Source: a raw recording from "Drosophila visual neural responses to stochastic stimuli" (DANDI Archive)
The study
The authors manipulate ion channel expression in single cell types of the Drosophila motion-detection circuit and ask how the timing of excitatory and inhibitory inputs bears on the speed tuning of the direction-selective cells T4 (light edges) and T5 (dark edges).

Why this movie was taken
It is one recording of many, collected to compare T4/T5 responses between manipulated and control flies. Going by its label (T4T5_GC6f_Mi1), this female is a genetic control: Mi1 driver, no manipulation. The optic lobe of the living fly is imaged by two-photon microscopy (930 nm excitation); T4 and T5 carry GCaMP6f, which brightens as calcium rises. Left: fluorescence, fixed contrast. Right: dF/F against each pixel's 25th percentile in this clip, from -29.1% (black) to +264.0% (white), dim pixels damped. Visual stimuli were used in the session, but what was shown during this clip, and when, is not stored. The clip covers 0 to 59.69 s (raw frames 1-780 of 12762). Four raw frames are averaged per movie frame, about 0.31 s each at the stated 13 Hz (the series header's 3 Hz is taken to be an error), so faster changes are blurred. Smoothed by 1 px, enlarged 2x; scale not recorded. Stored frames appear already motion-corrected, which can leave black margins and jumps; bleaching is uncorrected. Stripes or uniform flicker are probably stray stimulus light. The view may be rotated or mirrored.

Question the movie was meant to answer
Does calcium in T4 and T5 neurons of this control fly change during the session, and if so, where and when?

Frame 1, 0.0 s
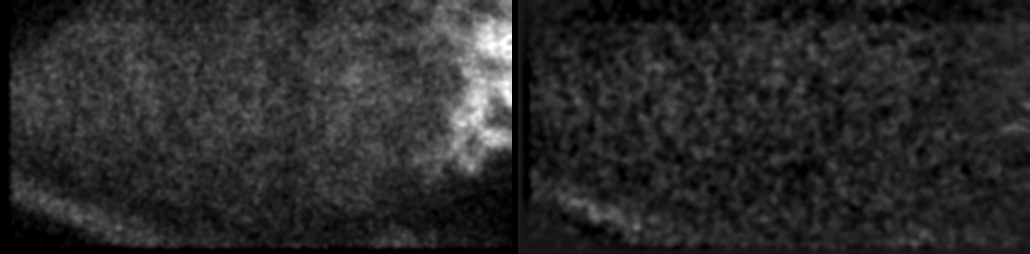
T4 and T5 are the first direction-selective neurons of the fly's ON and OFF motion pathways. From other work, T4 dendrites in medulla layer 10 compare excitation from Mi1 and Tm3 with offset inputs from neighbouring columns, including inhibitory Mi4, C3 and CT1. T5 dendrites in the lobula do the equivalent for dark edges. Both send axons to the lobula plate, where four subtypes, each tuned to one cardinal direction, terminate in separate layers. The relative timing of excitation and inhibition should help set their preferred speed, which is why the study alters channels in inputs such as Mi1. This control, with Mi1 unaltered, shows what the intact circuit does.

Here T4/T5 processes fill a broad, dim neuropil, probably lobula plate terminals, though layers cannot be resolved. The much brighter clumps at one edge are probably packed cell bodies or neurites; they stay near their own baseline in dF/F, so their brightness reflects abundant indicator or resting calcium rather than a current response. Most of the neuropil is also near baseline with only noise-like speckle, so the population looks quiet. A thin band along the neuropil's margin is slightly raised, which could be modest calcium, early unbleached signal or residual movement.

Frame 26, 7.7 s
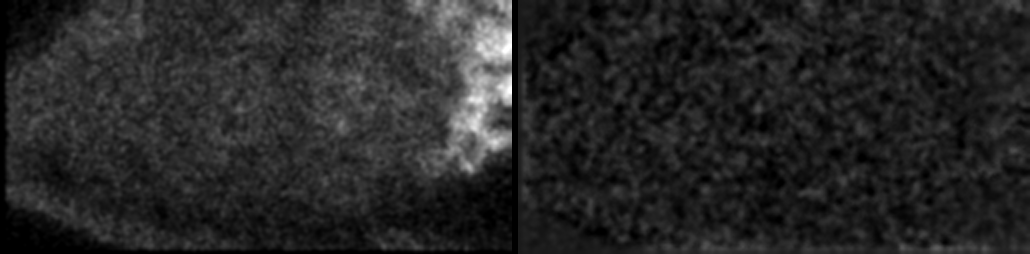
T4 and T5 stay almost quiet over these 7.7 s: no strong GCaMP6f rise appears and none spreads. The one exception is a faint patch in mid-neuropil, about 15 percentage points above its surroundings from roughly 0.9 to 2.5 s and visible in raw fluorescence too. The bright clumps hold still meanwhile, so a small calcium rise in a few processes is possible, although a slight depth change could do the same. The general quiet fits cells that are silent unless an edge moves in their preferred direction. In other work, T4 and T5 hardly respond even to full-field flashes (PMC13211874), probably because excitation and inhibition arriving without the right offset leave the membrane below the level that opens calcium channels. Whether the fly saw no motion, or motion that did not drive these terminals, cannot be told here.

The raised margin band noted at the start fades within about 2.5 s while the tissue outline shifts slightly, so residual movement, perhaps with early bleaching, explains it better than calcium. The slight overall dimming is also more likely bleaching, with a little less background light, than a drop in activity. The bright clumps hold steady, supporting the view that they reflect indicator content or resting calcium.

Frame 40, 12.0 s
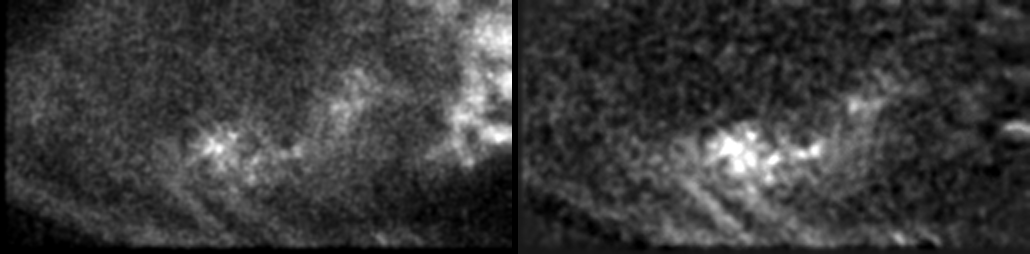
A local group of T4/T5 processes breaks the silence with a strong calcium rise. The neuropil stays at baseline until about 10.8 s. By 11.1-11.4 s a weak patch of GCaMP6f signal appears at its margin, and by 12.0 s a brighter patch lies deeper in the neuropil. Its core reaches the top of the dF/F range (about +264%), and a weaker band trails toward the bright clumps.

Depolarisation opening voltage-gated calcium channels in these terminals is the probable cause. Columns keep their map of visual space, so the shifting active site probably means that an edge is crossing neighbouring receptive fields. Background light in tissue-free gaps climbs at the same moment, most likely stray light from a brightening display, so a bright edge driving T4 is the best guess. Most of the neuropil stays far dimmer than the patch, so stray light cannot itself make the response.

Thin parallel streaks running from the active patch to the margin are probably axons carrying the same activity. Paired light and dark spots at the clumps show a small tissue shift at 12.0 s, much smaller than the travel of the patch.

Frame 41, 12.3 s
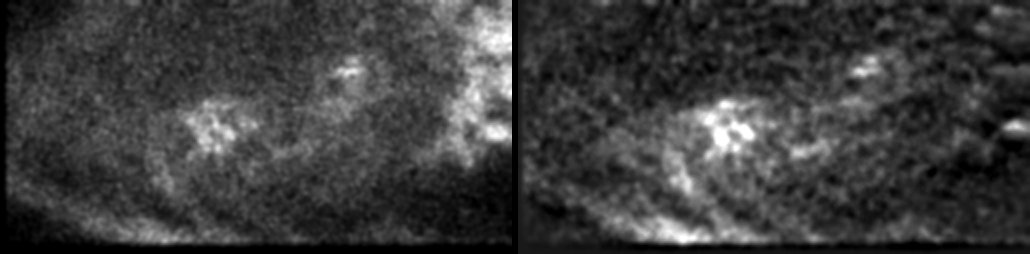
The T4/T5 response carries on, but the set of active processes is changing. The strong calcium patch stays near the top of the dF/F range and now breaks into several bright spots with darker gaps, probably separate terminals or small groups of them. Its centre sits deeper in the neuropil, away from the margin, while the band trailing toward the bright clumps weakens and a compact focus nearer the clumps moves the same way.

The clumps shift only about a tenth as far, so a rigid shift of the tissue does not explain this; local distortion remains possible. More likely, calcium is falling in some terminals as neighbouring ones are recruited, as an edge crossing adjacent receptive fields would do.

The parallel streaks have thinned to one strong, curved streak between the patch and the margin, as if neighbouring axons take turns. Where it meets the margin, a narrow band brightens. It lies apart from the main neuropil across a dimmer gap, so it is either a second site of T4/T5 activity or tissue brought in by the shift.

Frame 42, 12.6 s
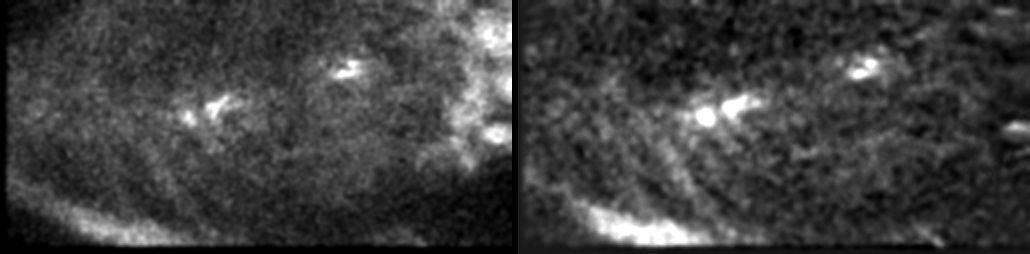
Within about 0.3 s the active T4/T5 terminals condense from a cluster to two compact sites, while the focus nearer the bright clumps stays active in place. GCaMP6f signal falls in the spots on the side facing the margin, and the two that remain lie where weaker spots stood on the far side. The active centre therefore keeps moving away from the margin, as terminals behind it clear calcium and those ahead are driven. Summed over the neuropil the signal hardly changes, so the response is being passed on rather than lost.

The margin band meanwhile brightens to about twice its resting fluorescence, far more than the small, receding shift of the clumps could cause, and fine streaks still run from it into the neuropil. This is probably real calcium in a second compartment of the same system. T4 dendrites lie only in medulla layer M10 and T4 axons end in the lobula plate (PMC6361130). The thin band, separated by a dim gap and joined by streaks, therefore fits T4 dendrites in M10, with axons running to active terminals. A bright edge crossing the eye would drive both; the identification is anatomical inference, since no marker separates the layers.

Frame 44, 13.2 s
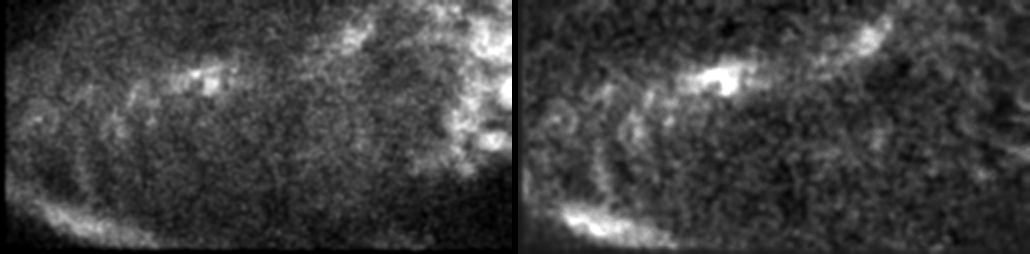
The T4/T5 response continues without a real break, and the active sites keep moving away from the margin. At 12.9 s both bright sites and the focus nearer the clumps look like a diffuse haze, but the signal summed over the neuropil drops only about 6%, and the haze already lies farther along the direction of travel. The tissue jumps back to its resting position at that moment, so blurring across the averaged frames probably explains the haze, not a collapse of calcium. By 13.2 s the main site is again near the top of the dF/F range, farther from the margin, and the other focus is weaker and nearer the limit of the imaged field.

The margin band stays strongly raised although the clumps are back in place, which favours calcium there over movement. Its active part slides along the band away from the clumps while the neuropil's active zone moves on, as two retinotopic maps of the same passing edge would do.

Weak spots now join the foci into a loose arc, perhaps one row of columns or one terminal layer. The shifting centre is best read as recruitment of neighbouring terminals, with movement blurring single frames.

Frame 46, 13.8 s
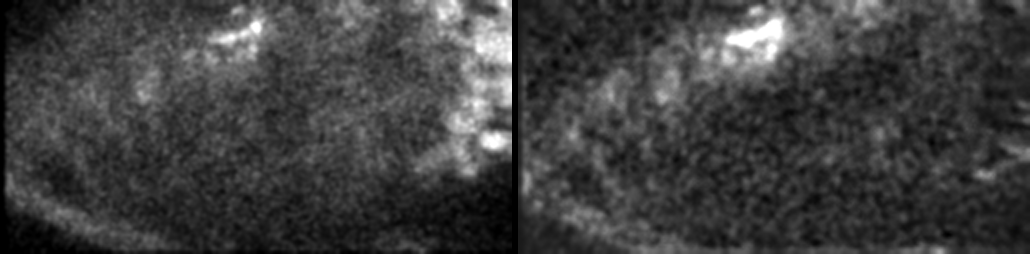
Calcium stays high in a small group of T4/T5 processes, and the active zone moves on toward the limit of the imaged field, its brightest part also edging toward the bright clumps. At 13.5 s the strong signal narrows to a thin core, while a weak haze of GCaMP6f signal extends ahead of it. By 13.8 s the brightest spots, again at the top of the dF/F range, lie where that haze was, and the previous site has faded to weak patches. The clumps stay still and the weaker spots farther along the arc shift only slightly, so rigid motion does not account for the displacement. Neighbouring terminals recruited in turn, as an edge crosses adjacent receptive fields, is the best explanation.

The second focus leaves the view or fades. The margin band falls to about half its peak but is still clearly raised, and it declines smoothly over several frames with no matching tissue shift. That is the course expected of calcium being cleared from T4 processes after the edge has passed their part of the map, rather than of tissue slipping out of focus.

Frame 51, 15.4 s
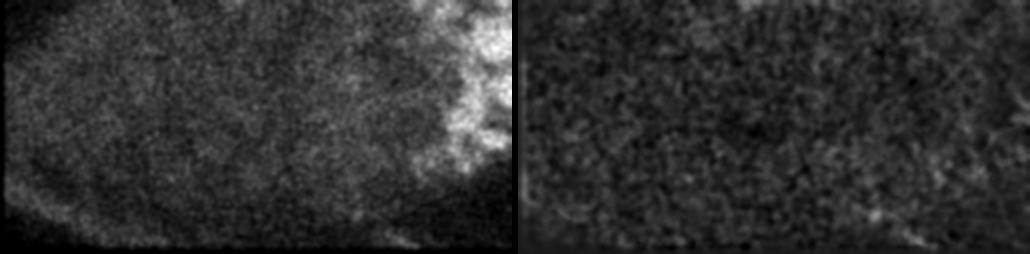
The T4/T5 response ends within about 1.3 s, returning the visible neuropil close to the quiet state it had before 11 s. At 14.2 s the strong group is already thinner and patchier. By 14.5 s it is a compact spot at the limit of the imaged field, and by 15.1 s almost nothing remains above the speckle. The weaker spots along the arc fade over the same period. The likely cause is that excitation stops and the terminals repolarise, closing calcium channels while pumps and buffers clear calcium, with GCaMP6f lagging behind. The last activity lies farther along the earlier direction of travel while the bright clumps hardly move, so the active zone has probably passed into terminals outside the view.

The margin band also returns nearly to its resting level by 15.1 s, ending with the neuropil response. Background light stays higher than before the response, which fits a display left bright after a light edge crossed it. The terminals nevertheless fall silent, so steady brightness alone does not keep T4 active. A small streak at the tissue edge below the clumps at 15.4 s is probably movement.

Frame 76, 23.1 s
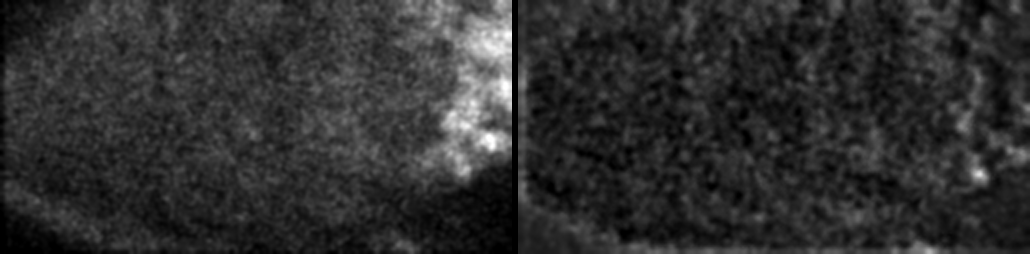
T4 and T5 stay close to rest for nearly 8 s after the response, with one weak exception. At 15.7 s a broad, faint patch of GCaMP6f signal comes up abruptly near the bright clumps, from about 24% to 41-46% dF/F, and stays in the same place for roughly 2 s before sinking away by 19 s. It does not travel, is far dimmer than the 12-14 s event, and starts in the same frame as a tissue shift, so a change of focus exposing other neurites explains it better than a response. A small calcium rise from subthreshold or non-preferred input remains possible. Background light stays raised while the neuropil is quiet, so the display was probably steadily bright, and the terminals fall silent once effective motion ends rather than firing on by themselves.

Small spots at the clumps' edge come and go from 15.7 s with the same shifts. By 23.1 s one is brightest, beside light and dark strips along that edge, while the opposite margin brightens and its outline shifts. Changes at both borders at once point to tissue movement, although a real rise in one cell body cannot be excluded.

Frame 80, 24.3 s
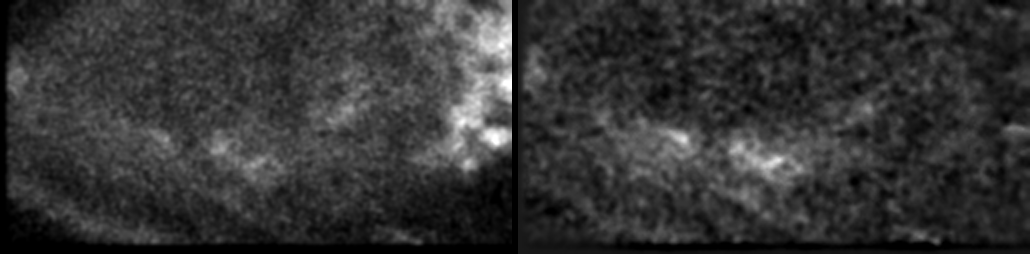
A second T4/T5 response begins, about 8 s after the first ended and 12 s after it began, so these processes still respond after their long quiet. A weak haze of GCaMP6f signal at 23.4 s becomes several distinct sites by 23.7 s, and by 24.0 s a broad band extends along the neuropil, with a fainter oblique arm toward the bright clumps. Sites far apart along the band rise almost together, in raw fluorescence too. That probably means many terminals were driven at once, as a wide moving edge could do.

By 24.3 s the signal has condensed into two main sites lying farther from the nearby margin. The clumps and margin shift much less, so rigid motion does not explain this; recruitment of neighbouring terminals in turn is the likelier cause.

The margin band, which more than doubled in the first response, stays near its resting level while the neighbouring neuropil is strongly active. If that band holds T4 dendrites, this response is carried by other cells, probably T5. A faint new patch also starts at the neuropil's far end, away from the clumps.

The spot at the clumps' edge is gone by 24.0 s as the imaged outline shifts, which supports movement rather than a cell-body response at 23.1 s.

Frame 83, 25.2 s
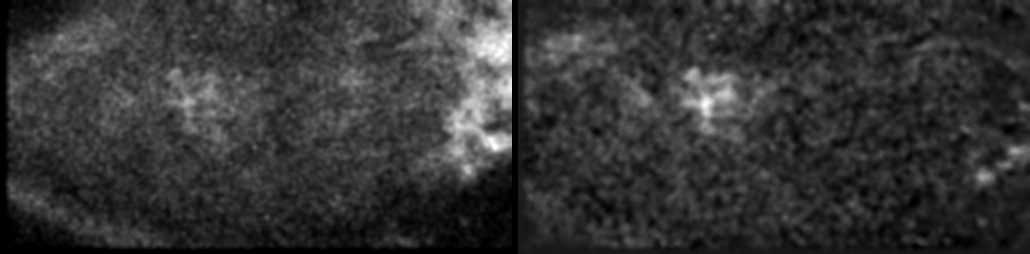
The T4/T5 response continues, with the active zone moving progressively across the neuropil. The two sites seen at 24.3 s give way at 24.6 s to several weaker spots farther from the nearby margin. By 24.9 s these gather into one cluster of small, closely packed spots, probably individual terminals, and by 25.2 s a brighter, irregular group lies farther still in the same direction. A haze of GCaMP6f signal lingers where the neuropil was active and fades by 25.2 s, as expected if earlier terminals are clearing calcium while neighbours are newly driven.

A weaker patch at the neuropil's far end, away from the clumps, moves the same way. The nearby margin and clumps stay almost still, so a rigid shift is unlikely. The steady advance strengthens the case for an edge crossing neighbouring receptive fields, though local distortion could produce some of it.

The spots returning along the clumps' edge are probably movement.

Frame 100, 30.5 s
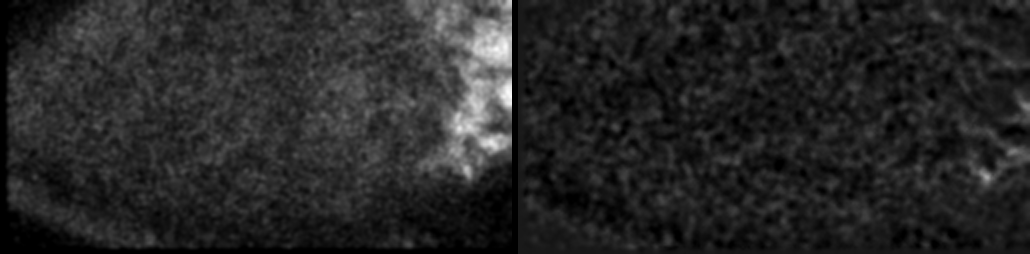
The second T4/T5 response ends and the neuropil returns to rest. By 26.2 s the compact cluster is gone and only weaker, scattered GCaMP6f spots remain, at the limit of the imaged field and somewhat nearer the bright clumps. By 27.1 s they too are nearly lost in speckle, and no lasting rise follows through 30.5 s. The active zone probably passed out of view as the terminals behind it repolarised and cleared their calcium. Tissue movement contributes at 26.2 s, when light-dark pairs sharpen along the clumps.

Both responses last about 3 s, begin roughly 12 s apart, travel the same way and fade near the limit of the field, as repeated moving edges would make them do. They differ in one respect. Background light rose with the first response and stayed up; during this one it falls and stays down, also in gaps free of labelled tissue. The display therefore probably brightened the first time and darkened now. T4 respond to moving brightness increments and T5 to decrements (PMC5582866), so the second response is probably T5 and the first probably T4. The quiet of the margin band this time fits that reading.

The spots along the clumps' edge wax and wane without matching the neuropil response, so they remain more likely movement than cell-body calcium.

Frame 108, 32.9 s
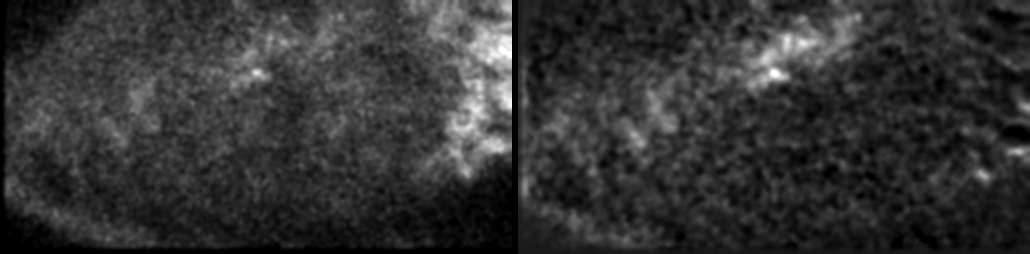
A third T4/T5 response begins, this time entering from the opposite side. The neuropil stays at rest until a faint GCaMP6f rise appears at the limit of the imaged field at 32.0 s. By 32.6 s an oblique band is active there, with a weaker group lying along the same line farther from the bright clumps. By 32.9 s the band extends deeper into the neuropil and resolves into several compact spots, probably terminals, also visible in raw fluorescence. Calcium is probably entering many terminals together as they depolarise.

The main band advances deeper frame by frame, as an edge crossing neighbouring receptive fields could produce. The clumps shift slightly at 32.9 s and gain light-dark pairs, so movement adds to this last step, but they shift much less than the active sites. The margin band also begins to brighten.

This onset comes about 8.6 s after the second, against roughly 12 s before. That does not argue against a regular stimulus, because an edge coming from the other side would reach the receptive fields seen here at a different point in its sweep. Where the first two responses left the view, this one enters, which suggests reversed motion and a different T4/T5 subtype.

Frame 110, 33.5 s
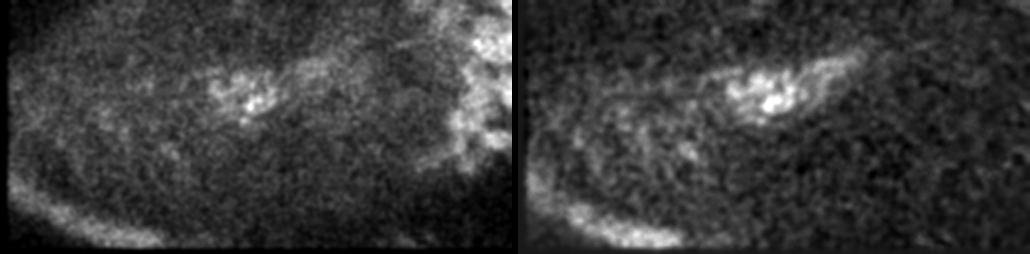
The third T4/T5 response strengthens and spreads to more processes. At 33.2 s the scattered spots give way to one dense core at the top of the dF/F range, slightly deeper in the neuropil, with a weaker streak toward the bright clumps. By 33.5 s that core has opened into a wider cluster of bright spots and dark gaps, joined to a thin, stranded arm toward the clumps. Calcium is probably still entering, with newly driven terminals joining a group whose GCaMP6f has not yet decayed. The weaker group farther from the clumps becomes diffuse, with a few small spots.

The margin band brightens into a crescent in both views, as it did in the first response, climbing from about 20% to over 80% dF/F in 0.6 s. The clumps have returned to their usual place and keep their pattern while it climbs, so neither sideways movement nor a general change of depth explains it well. Real calcium is the better reading, probably in T4 dendrites of medulla layer 10. Its active part grows from the end away from the clumps toward them, the reverse of the first response, just as the travel in the main neuropil is reversed.

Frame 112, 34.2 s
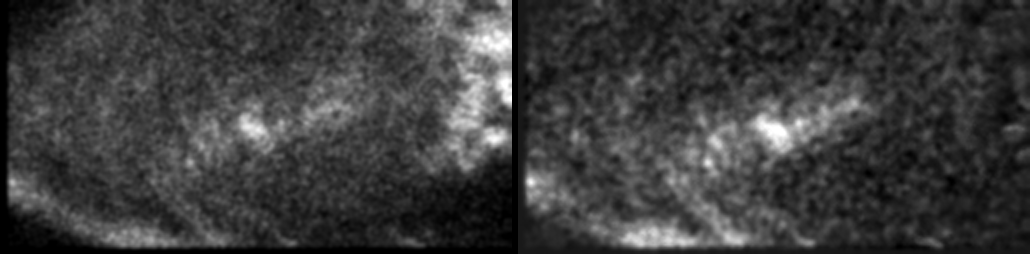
The third T4/T5 response persists but concentrates in fewer processes as the active zone moves deeper into the neuropil. By 33.8 s the wide cluster has shrunk to three compact spots, probably terminals still driven or not yet cleared of calcium, and the arm toward the bright clumps spreads into a haze. By 34.2 s they have merged into one site, still near the top of the dF/F range, and a weaker arm stands out deeper than before. The clumps barely move and the signal summed over the neuropil stays level, so neighbouring terminals being recruited in turn explains the advance better than a rigid shift; slight blurring may soften single frames.

The weaker group and the core now form a loose arc, perhaps one row of columns, and thin strands run from it to the margin. The margin band peaks at 33.8 s, at about twice its resting fluorescence, then dims as those strands strengthen beside it. Similar strands joined margin and neuropil in the first response. T4 dendrites in medulla layer 10 becoming active, with axons carrying the signal to lobula plate terminals, would give this picture. Background light in tissue-free gaps is rising, so a bright edge is the probable drive.

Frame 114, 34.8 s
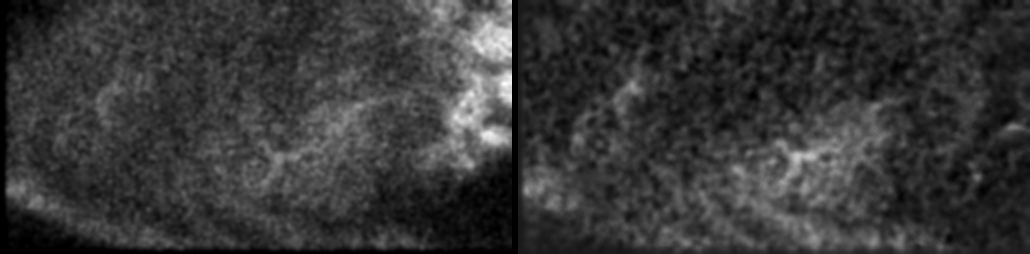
The third T4/T5 response is subsiding while its active zone still advances. The core is still near the top of the dF/F range at 34.5 s, but as a thin, bent strand with a separate spot beside it, closer to the margin. By 34.8 s only a weak, branching strand remains, within a diffuse GCaMP6f haze whose centre lies closer still to the margin and to the bright clumps. Drive is probably ending in terminals already crossed, which are clearing calcium, while the last ones along the path are reached. The branching suggests fine neurites or linked terminals rather than one compact ending. The arm toward the clumps fades with it.

Signal over the active area falls by about a third in 0.3 s, which GCaMP6f decay can nearly account for; the tissue also shifts at 34.5 s, so movement may sharpen the drop. At 34.5 s several parallel streaks run between the core and the margin, and by 34.8 s they have blurred. Similar streaks came with the first response, so they are probably T4 axons linking the margin band to its terminals. The margin band is fading too. Faint strands at the end away from the clumps could be neurites in focus or weak activity.

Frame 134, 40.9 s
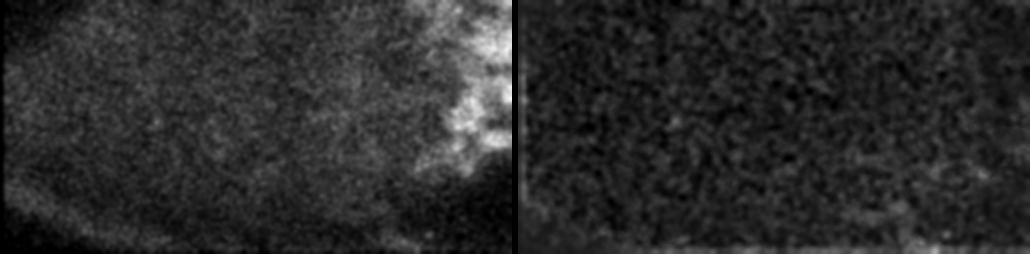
The third T4/T5 response is over, and the neuropil rests for the remainder of this interval. At 35.1 s a last haze lies near the margin on the side of the bright clumps, and by 35.7 s only faint GCaMP6f patches remain, so the terminals have probably repolarised and cleared most of their calcium. At 36.9 s a thin, tapering strand reappears there, with fainter strands at the end away from the clumps, and both are gone by 37.8 s. The end of the margin band brightens and fades with them, so a brief depth change probably exposed these neurites, although weak renewed calcium entry is possible. No rise stands out in the neuropil from 38.8 to 40.9 s. Spots at the tissue border are probably movement.

This response again lasted about 3 s. It began at the limit of view and ended close to the margin, where the first had begun, so it retraced the first response's path in reverse. Background light again stays raised afterwards, and the margin band took part in both. A bright edge moving the opposite way, exciting a different T4 subtype, would do this; the subtypes' layers cannot be resolved here.

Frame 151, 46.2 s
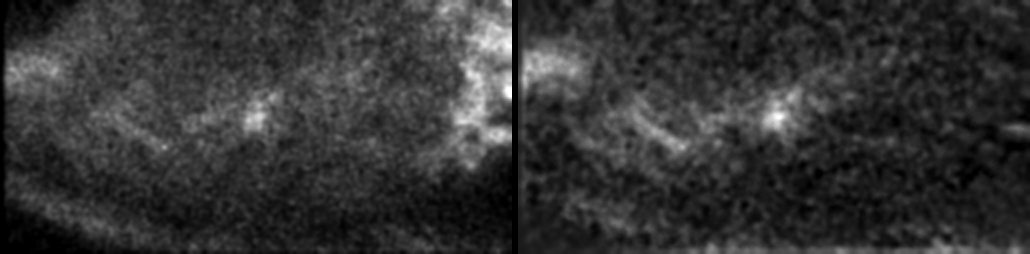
A fourth T4/T5 response begins after the terminals rest until at least 44.0 s. GCaMP6f signal first rises at the limit of the imaged field at 44.3 s. By 45.2 s a cluster of small spots, probably terminals, is active slightly deeper, and by 46.2 s a compact site in mid-neuropil is bright in both views. A patch at the end away from the bright clumps advances in roughly the same direction and reaches about 90% dF/F, and thin strands between the two light up. Calcium is probably entering successive groups of terminals as they depolarise.

The response enters from the same side as the third, so an edge moving in a similar direction could explain both. The margin band, strongly active in the third, stays near rest, while the far-end patch is much brighter than it was then. That suggests the partner cell type. If the margin band holds T4 dendrites, the far-end patch may hold T5 dendrites in lobula layer 1, with the strands as their axons, but this is a guess from position. The onset comes about 12 s after the third, as the second followed the first.

By 46.2 s the clumps shift slightly and gain light-dark streaks, so movement may help expose the strands, but it poorly explains the stepwise advance.

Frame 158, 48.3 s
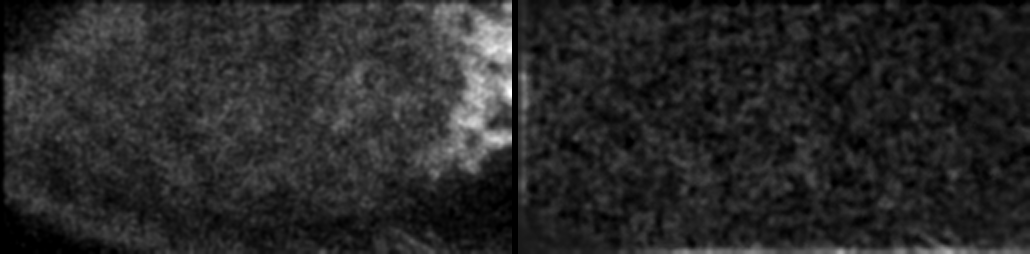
The fourth T4/T5 response crosses to the side next to the margin, then ends. By 46.5 s the compact mid-neuropil site has faded to a haze, while a thin strand and a few spots light up nearer the margin. By 46.8 s a weaker, broken band of GCaMP6f signal lies closer still, roughly parallel to it. Many terminals along this band are raised together, as a wide edge reaching a new row of receptive fields could do. The patch at the end away from the bright clumps fades too. By 47.4 s only a trace remains, and the neuropil is quiet by 48.3 s, so the terminals have probably repolarised and cleared their calcium.

The clumps shift by far less than the active zone travels, arguing against a rigid shift. The compact site breaks up within 0.3 s while the summed signal falls less than a tenth, so activity is mostly being handed on, perhaps blurred by movement.

Like the third, this response lasts about 3 s and travels toward the margin, ending where the second began. Background light falls as it ends, the reverse of the third. A dark edge moving in the third's direction, driving T5, is therefore the likely cause.

